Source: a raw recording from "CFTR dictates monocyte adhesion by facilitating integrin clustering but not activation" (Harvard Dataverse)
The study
The authors ask how CFTR, the channel mutated in cystic fibrosis, affects monocyte adhesion and integrins. This part films monocytes in a flow chamber on three days, with or without the chemokine CCL2 and with 0, 10 or 50 µM CFTR inhibitor.

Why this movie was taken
It is one of many fields recorded to compare cell behaviour under flow between conditions; it was not chosen for any event. 'Adherence' names the assay, not what each cell does. The run is labelled '5P10I10CCL2'; the paper describes a P-selectin and ICAM-1 coating. Monocyte source (possibly human blood), inhibitor compound and timing, shear stress and time since flow began are unrecorded. No addition during the movie is recorded. Single-panel transmitted light with DIC-like relief, no fluorescence; integrins are not labelled. Dark bands at top and bottom appear to be channel walls. Flow is inferred to run right to left. 512 x 512 px, about 0.97 µm per pixel (inferred); 30 raw frames, 0.1 s apart (inferred), 0 to 2.9 s. Contrast is fixed, with no registration or shading correction; overall brightness changes, probably from illumination. Cell density differs between fields.

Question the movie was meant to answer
Under flow, with CCL2 and 10 µM CFTR inhibitor, which cells move, which stay in place, and how does each behave over about 3 s?

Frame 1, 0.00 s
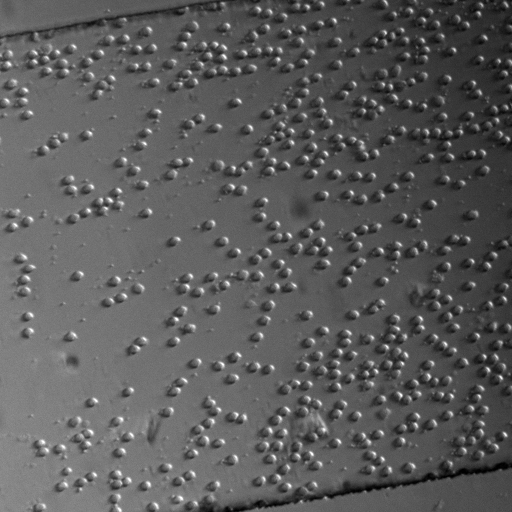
Monocytes are being drawn by flow across a surface that imitates inflamed endothelium, where they must brake before leaving the blood. In other work, PSGL-1 on leukocyte microvilli forms brief, force-bearing bonds with P-selectin, so cells tether and roll. CCL2 acting through CCR2 then signals inside the cell, through Rap1, talin and kindlin, to switch β2 integrins such as LFA-1 into the extended, high-affinity form that grips ICAM-1 and stops the cell. Affinity is not the only requirement: monocytes lacking CFTR have been reported to activate their integrins normally but fail to cluster them, which weakens adhesion (PMC13685610). The experiment asks whether a monocyte exposed to a CFTR inhibitor still changes from rolling to arrest when CCL2 is present; only cell motion can report it, since the integrins are unlabelled.

At this moment hundreds of cells, roughly 12 µm across, lie in the channel, more densely toward the presumed upstream end. Nearly all are round, without obvious spreading or a leading edge, so they have not visibly begun to crawl. Many sit in short chains and clusters, which could arise if held cells capture passing ones, though crowding or clumping beforehand would look similar. The much smaller particles among them are probably platelets or cell fragments. A single frame cannot separate arrested cells from rolling ones; roundness fits both, so displacement over the next frames must decide.

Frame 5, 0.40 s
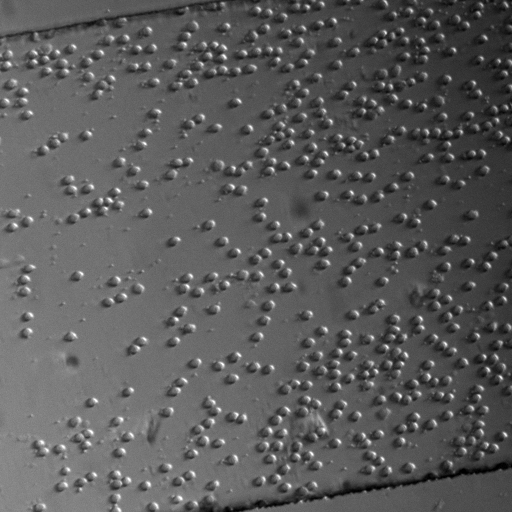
Most monocytes hold position against the flow, while a few show binding and release on a sub-second scale. Hundreds of cells keep their places over 0.4 s, which fits firm arrest. In two fields filmed the same day without CCL2 or inhibitor, a typical cell rolls about 2.6 µm/s, or 1 µm in this time, so ordinary rolling should already show; a long pause could still look the same.

In the crowded upper-middle region, two blurred cells already touching neighbours at 0.00 s each move about 9–10 µm downstream. One then slows and sharpens beside residents, the other enters a nearby cluster. A third, in the dense cluster near the lower wall, sharpens by 0.1 s after about 3 µm. All three are probably settling closer to the coating as new bonds or neighbouring cells slow them. A few others slip only about 1–3 µm, as expected if selectin bonds break at the rear while new ones form ahead.

The top cell of the chain at the downstream edge stays nearly still until 0.3 s, then is gone by 0.4 s, leaving only a faint trace and a second blur about 18 µm downstream. Its bonds probably failed together, so staying put briefly did not mean stable integrin anchorage. These motions also support right-to-left flow.

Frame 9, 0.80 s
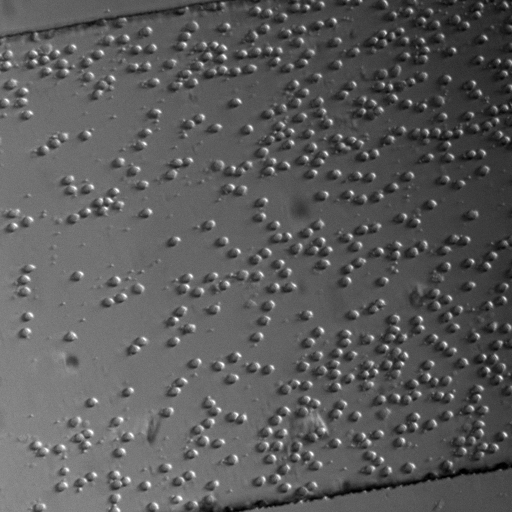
The population remains mostly held, with a small minority creeping as bonds turn over. Over this 0.4 s nearly all monocytes keep their positions and rounded outlines, and I see no clear new capture or detachment. The cells left in the downstream-edge chain have not moved since losing their top member, so each is probably anchored to the coating itself, not dependent on that neighbour.

Movement differs even between adjacent cells. One monocyte in the lower half, at the edge of a dense group, moves 3–4 µm downstream, mostly after 0.6 s. Another, in a small downstream cluster, moves about 3 µm toward the outlet. In the upper-middle crowd, the cell that entered a cluster in the last interval slips about 4 µm more beneath its neighbours. The lower cell of a pair near the outlet creeps about 1 µm, close to ordinary chemokine-free rolling, while its partner stays put. Since neighbours feel similar drag, they probably differ in bond number or strength. Slow, uneven slipping suggests P-selectin bonds without full integrin arrest, but weak LFA-1–ICAM-1 binding would look similar, and CFTR's contribution cannot be read from one condition.

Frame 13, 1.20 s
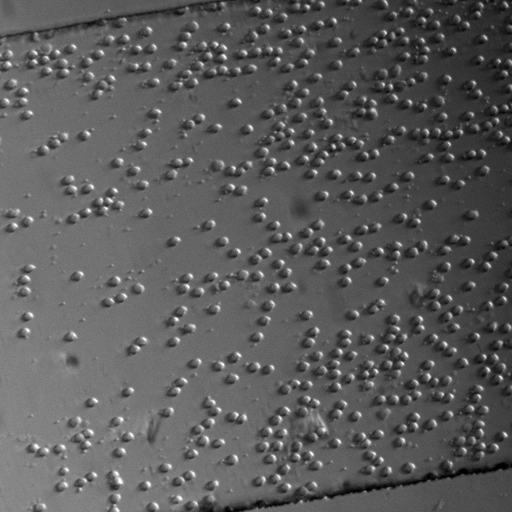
The same minority of monocytes keeps moving, which points to lasting differences in grip, while most cells remain rounded and in place. The cell at the edge of the dense lower group slips another 5 µm or so, averaging about 10 µm/s over two intervals. In the pair near the outlet, the lower monocyte advances about 1 µm again and its partner holds. Repeated slipping favours selectin-style bond turnover, though weak integrin bonds remain possible.

In the upper-middle crowd, the monocyte that had been creeping through its cluster slides past a resident, about 14 µm downstream, with more than half of this by 0.9 s, then slows against the cells beyond. At 1.0–1.2 s another cell in this crowd blurs and shifts about 7 µm onto its neighbours. At the same time, a cell in a small cluster near the lower wall appears to shift onto the cell ahead, though overlap hides its path. Bonds probably failed and were replaced within a few cell radii, or neighbours physically blocked the cells. Stopping this way need not mean that CCL2 activated LFA-1.

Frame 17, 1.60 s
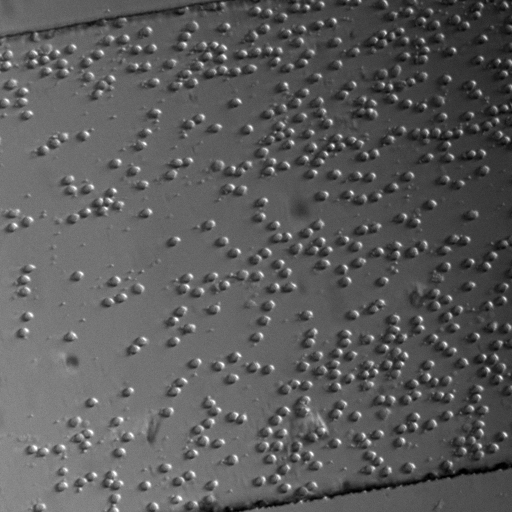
Most monocytes still hold firm, while weakly bound ones keep stepping from one short-lived hold to another. In the upper-middle crowd, the cell that settled beside residents by 0.4 s breaks away from them and advances 8–9 µm, most of it within one 0.1 s step. Such a jump would fit the loss of a load-bearing membrane tether, which makes neutrophils rolling on P-selectin jerk forward (PMC4928115), though no tether can be resolved here. Several scattered cells creep 2–4 µm. The lower cell of the outlet pair again slips about 1 µm while its partner stays put. Such different speeds under similar drag fit varying numbers of P-selectin bonds, with weak LFA-1–ICAM-1 binding still possible.

Contact with neighbours also shapes motion. In a trio near the lower wall, one cell stays beside the others until 1.4 s, then by 1.5 s jumps about 10 µm onto them and wedges farther between them by 1.6 s, so its bonds probably failed together and the neighbours caught it. The overlapped cluster from the last note now resolves into three separate round cells, which suggests that the incoming cell slid over or around its neighbours and was retained there. That retention could come from the coating, from cell–cell adhesion or from simple obstruction, so it does not demonstrate integrin arrest.

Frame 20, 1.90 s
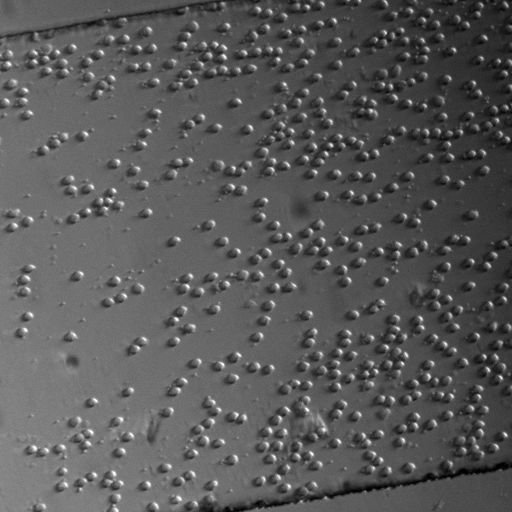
The monocyte layer is in a quiet phase: almost every cell keeps its bonds, and I see no clear capture or detachment over 0.3 s. The cell that jumped onto its neighbours near the lower wall stays where it came to rest at about 1.6 s, so its new hold has lasted about 0.3 s. That does not establish integrin arrest, because the monocyte lost earlier from the downstream-edge chain also held briefly before letting go.

The few weakly held cells slip rather than jump. In the dense cluster near the lower wall, the cell that settled at 0.1 s and has been creeping since then advances about 3 µm more, pressing between residents. In the upper-middle crowd, the cell that slid past a resident earlier creeps about 2 µm, and the lower cell of the outlet pair about 1 µm while its partner stays put. Small repeated steps by the same cell fit bonds that turn over a few at a time, probably P-selectin–PSGL-1, although weak LFA-1–ICAM-1 bonds remain possible. The held cells remain rounded, so any firm grip has not yet led to visible spreading.

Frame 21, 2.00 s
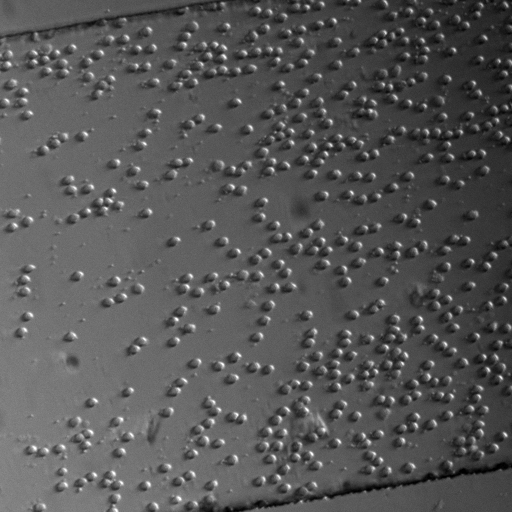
Almost every monocyte keeps its grip through this 0.1 s, while bond turnover continues in one or two weakly held cells. At the outlet-side edge of the upper-middle crowd, the monocyte that broke away at 1.5 s shifts about 2 µm downstream and stays in view. That is roughly 20 µm/s within this step, much faster than its creep just before, so one or more bonds probably released before others, or new ones, took up the load. This fits P-selectin–PSGL-1 tethering without firm integrin arrest, but weak LFA-1–ICAM-1 bonds could also fail this way.

In the dense cluster near the lower wall, the creeping cell shifts another 2 µm and blurs while those around it stay put, so it is probably lifting away from the coating; overlap makes this less certain. The lower cell of the outlet pair shows no clear step, although at its steady rate of about 3 µm/s little movement would be expected in 0.1 s. I see no clear capture or detachment among the resident cells.

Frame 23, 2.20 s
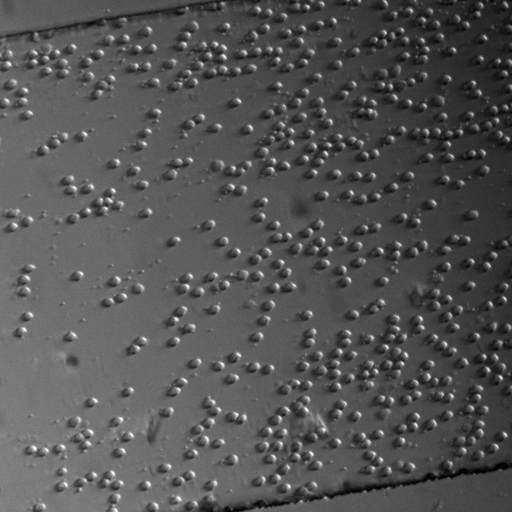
Most monocytes keep holding, but one creeping cell in the dense cluster near the lower wall has probably just lost its last bonds. The cell that shifted and blurred at 2.00 s moves another 3 µm and blurs further by 2.10 s, then is missing by 2.20 s, leaving a gap between cells that have not moved. It had crept about 15 µm through this cluster since 0.1 s, so it was never firmly arrested, and its blurring was probably the start of release. Its path is not visible, so detachment is inferred. Contact with a cluster can evidently slow a monocyte without securing it, which argues against reading every stop as integrin arrest.

At the outlet-side edge of the upper-middle crowd, the monocyte that stepped at 2.00 s slips about 3 µm farther, more of it before 2.10 s than after, and remains bound. With no cell ahead to block it, attachment to the coating probably braked it, through P-selectin–PSGL-1 turnover or weak LFA-1–ICAM-1 binding. The lower cell of the outlet pair moves at most 1 µm.

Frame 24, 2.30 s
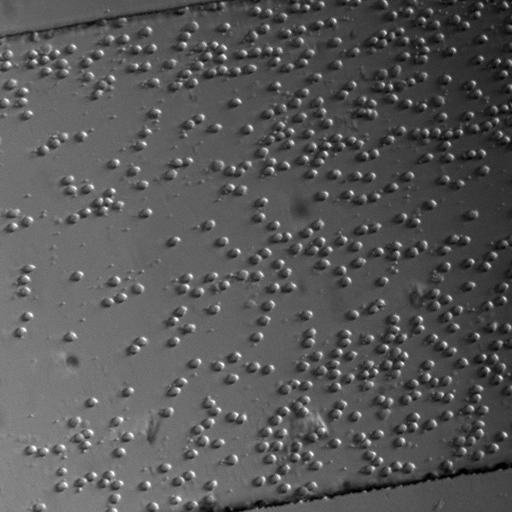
One monocyte near the lower wall has just been captured while the rest of the layer stays bound. It was absent at 2.10 s and appeared at 2.20 s as a blurred cell between residents in a short row. By 2.30 s it is sharper and about 2 µm farther along, while the cells on either side have hardly moved. It has probably slowed and settled closer to the coated surface, where P-selectin–PSGL-1 bonds could brake it. The downstream neighbour may also be blocking it, and 0.1 s is too short to distinguish a pause from LFA-1–ICAM-1 arrest. The gap left in the dense cluster lies about 70 µm upstream, roughly along the flow line, so this may be the lost cell recaptured after one fast passage, but another passing cell is equally possible.

Elsewhere I see no clear detachment or large step, and the lower cell of the outlet pair shows no resolvable slip. Cells around the gap left at 2.20 s stay put, so they were not relying on the missing cell for support; their own attachments to the coating probably carry the drag.

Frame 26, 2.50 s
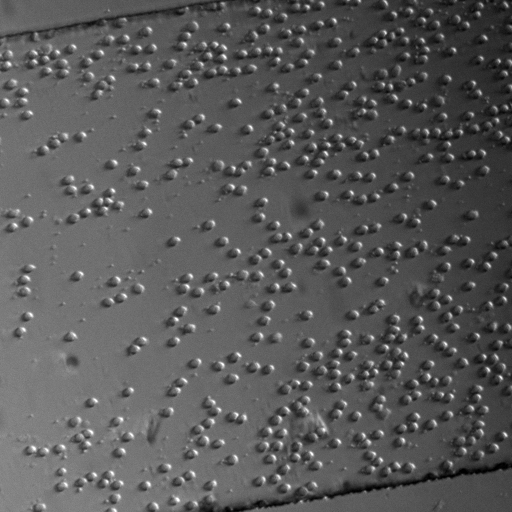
A monocyte breaks free from its pair and is probably recaptured within 0.2 s. At the downstream side of the dense lower group, the upper cell of a pair is held at 2.30 s. By 2.40 s a faint streak extends downstream from its place, and at 2.50 s a compact but still blurred cell lies at the end of that path, about 33 µm away. This is probably the same cell, though another arrival is possible. Its bonds probably failed together, then new ones, perhaps P-selectin–PSGL-1, slowed it. It lies just short of the next resident, so contact with that cell need not have stopped it. LFA-1 arrest cannot be judged from one frame, and its former partner holds.

Nearer the lower wall, another monocyte shifts about 11 µm around its neighbour, mostly by 2.40 s, and stays beside it. In the upper-middle crowd, a cell overlapping its cluster moves roughly one cell diameter over or between residents and begins to emerge on their downstream side, so contact slowed it without holding it. Toward the outlet, an isolated cell creeps about 2 µm, consistent with gradual bond turnover. Most others stay put.

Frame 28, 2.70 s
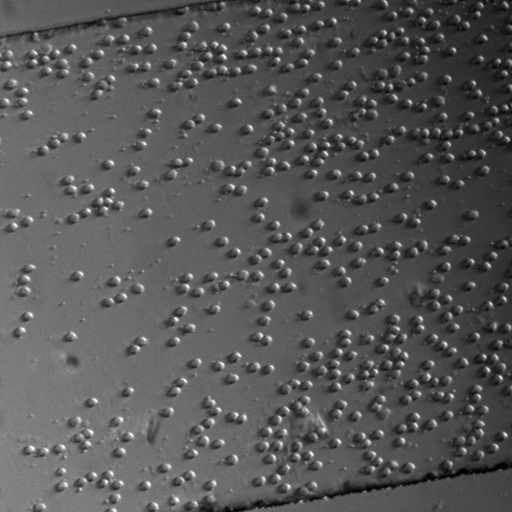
The monocyte that broke from its pair is braking in stages as it reaches a resident cell. It covered about 33 µm by 2.50 s, then creeps about 5 µm by 2.60 s and 4 µm by 2.70 s, sharpening as it settles nearer the surface. Most of its slowing came before contact, which points to new bonds with the coating, probably P-selectin–PSGL-1. By 2.60 s it is about one cell diameter from the resident, so obstruction or cell–cell adhesion may contribute to the last step. The resident hardly moves under the added load. Capture looks likelier now, but integrin arrest remains unproven because the cell was still moving in the last step.

Near the lower wall, the monocyte captured at 2.20–2.30 s goes the other way: it rides about 4 µm up and past its downstream neighbour and blurs at 2.70 s, so its grip is probably weakening. Toward the outlet, an isolated monocyte creeps about 3.5 µm, spread across both steps, and the cell at the outlet-side edge of the upper-middle crowd about 4 µm, as expected if bonds turn over a few at a time with no neighbour braking them. Nearly all other monocytes stay bound and rounded.

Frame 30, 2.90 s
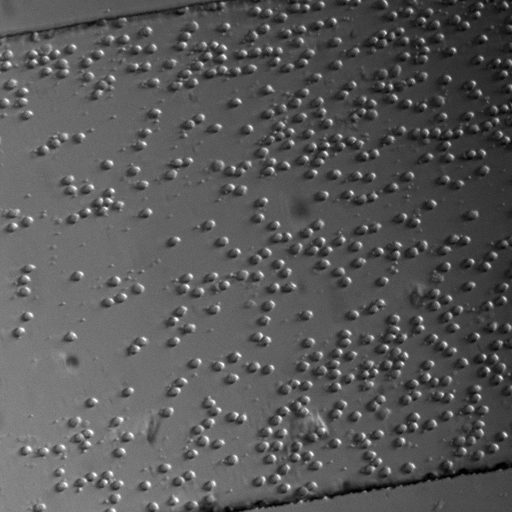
Most monocytes keep their hold to the end, while weak attachments still fail and re-form. Near the lower wall, the cell captured at 2.20–2.30 s, blurred beside its neighbour at 2.70 s, is reduced to a faint trace at 2.80 s and gone by 2.90 s, while the neighbour stays. Its path is unseen, so detachment is inferred; it had been held for only about 0.5 s, so its capture had not become stable arrest.

At the outlet-side edge of the upper-middle crowd, a monocyte slips about 3 µm downstream, more before 2.80 s than after, and sharpens, as expected if it settles closer to the coating. Toward the outlet, the leading cell of a loose row creeps about 3 µm. Both motions fit P-selectin–PSGL-1 turnover or weak LFA-1–ICAM-1 binding. The cell that broke from its pair creeps only about 1 µm more.

Thus, with CCL2 and 10 µM inhibitor, about 95% of cells end within 2 µm of where they began, without visible spreading. In two fields without CCL2 or inhibitor, only about a fifth do. This fits CCL2 turning rolling into arrest, although those fields are far sparser and also lack the inhibitor; no CFTR effect can be assigned.

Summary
Monocytes resist flow through bonds with a P-selectin and ICAM-1 coating. In other work, P-selectin–PSGL-1 bonds support rolling, and CCL2 signalling activates β2 integrins that arrest cells on ICAM-1. Of about 470 cells, some 95% were within 2 µm of their starting place, still round, at 2.90 s. A minority crept downstream in uneven steps, which suggests that bonds broke and re-formed a few at a time. Some attachments failed at once: cells disappeared by 0.40, 2.20 and 2.80 s while their neighbours held. The cell lost by 2.20 s had been creeping through a cluster since 0.10 s. The cell lost by 2.80 s had been captured beside a resident only about 0.5 s earlier. The clearest sequence is a cell at the edge of the dense lower group: it slipped about 9 µm by 1.20 s and slowed beside a partner. It probably broke free by 2.40 s, then braked over about 42 µm by 2.70 s near another resident. Holding, slipping, release and recapture therefore coexisted, with no visible spreading.

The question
The movie answers the motion question largely, but the mechanism only partly. Most cells stay in place, including nearly all those in chains and clusters. Individual slippers cover about 7–14 µm toward the outlet, and two in the upper-middle crowd about 35 µm. Comparison fields from the same day help. In two without CCL2 or inhibitor, only about a fifth of cells moved less than 2 µm in 2.9 s and the median cell rolled 7–8 µm. In one with 10 µM inhibitor but no CCL2, about half stayed. Two more fields with CCL2 and 10 µM inhibitor match this one, at about 95%. Holding here is therefore not simply rolling too slow to see, and CCL2 probably accounts for much of it. The comparison fields are few and much sparser, and one was filed as a rolling field. Three seconds cannot exclude long pauses. Without a field given CCL2 but no inhibitor, CFTR's contribution cannot be judged; LFA-1 is unlabelled and inhibitor efficacy unknown.

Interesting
1. The same cells slip repeatedly among still neighbours. An isolated cell toward the outlet creeps about 14 µm between 0.00 and 2.90 s, with no neighbour braking it. Most slippers move as fast as cells roll without CCL2, as if they were cells that had not arrested. Differences in PSGL-1, CCR2, or integrin activity or clustering could explain this, as could uneven coating. I am confident of the motion, not the cause. Tracking stained cells, or reversing the flow over the same patch, would separate cell from surface.

2. Slowing did not predict lasting adhesion: the dense-lower-group cell nearly stopped from 1.40 to 2.00 s, then probably let go, and a cell captured at 2.20–2.30 s was gone by 2.80 s. Their bonds may have been few, without integrin reinforcement. I am moderately sure that the released and recaptured cells of the first case are the same. Faster imaging with LFA-1 blockade or an activation-reporting antibody could test this.

3. Several moving cells slowed against residents, so neighbours may recruit or merely obstruct them; some then slid over or between those residents and emerged downstream. The small particles nearby, if platelets, could bridge cells. The contacts are clear, but their adhesive role is speculative. Testing could use sparse seeding, platelet removal with CD41 staining, and blockade of PSGL-1 or L-selectin.

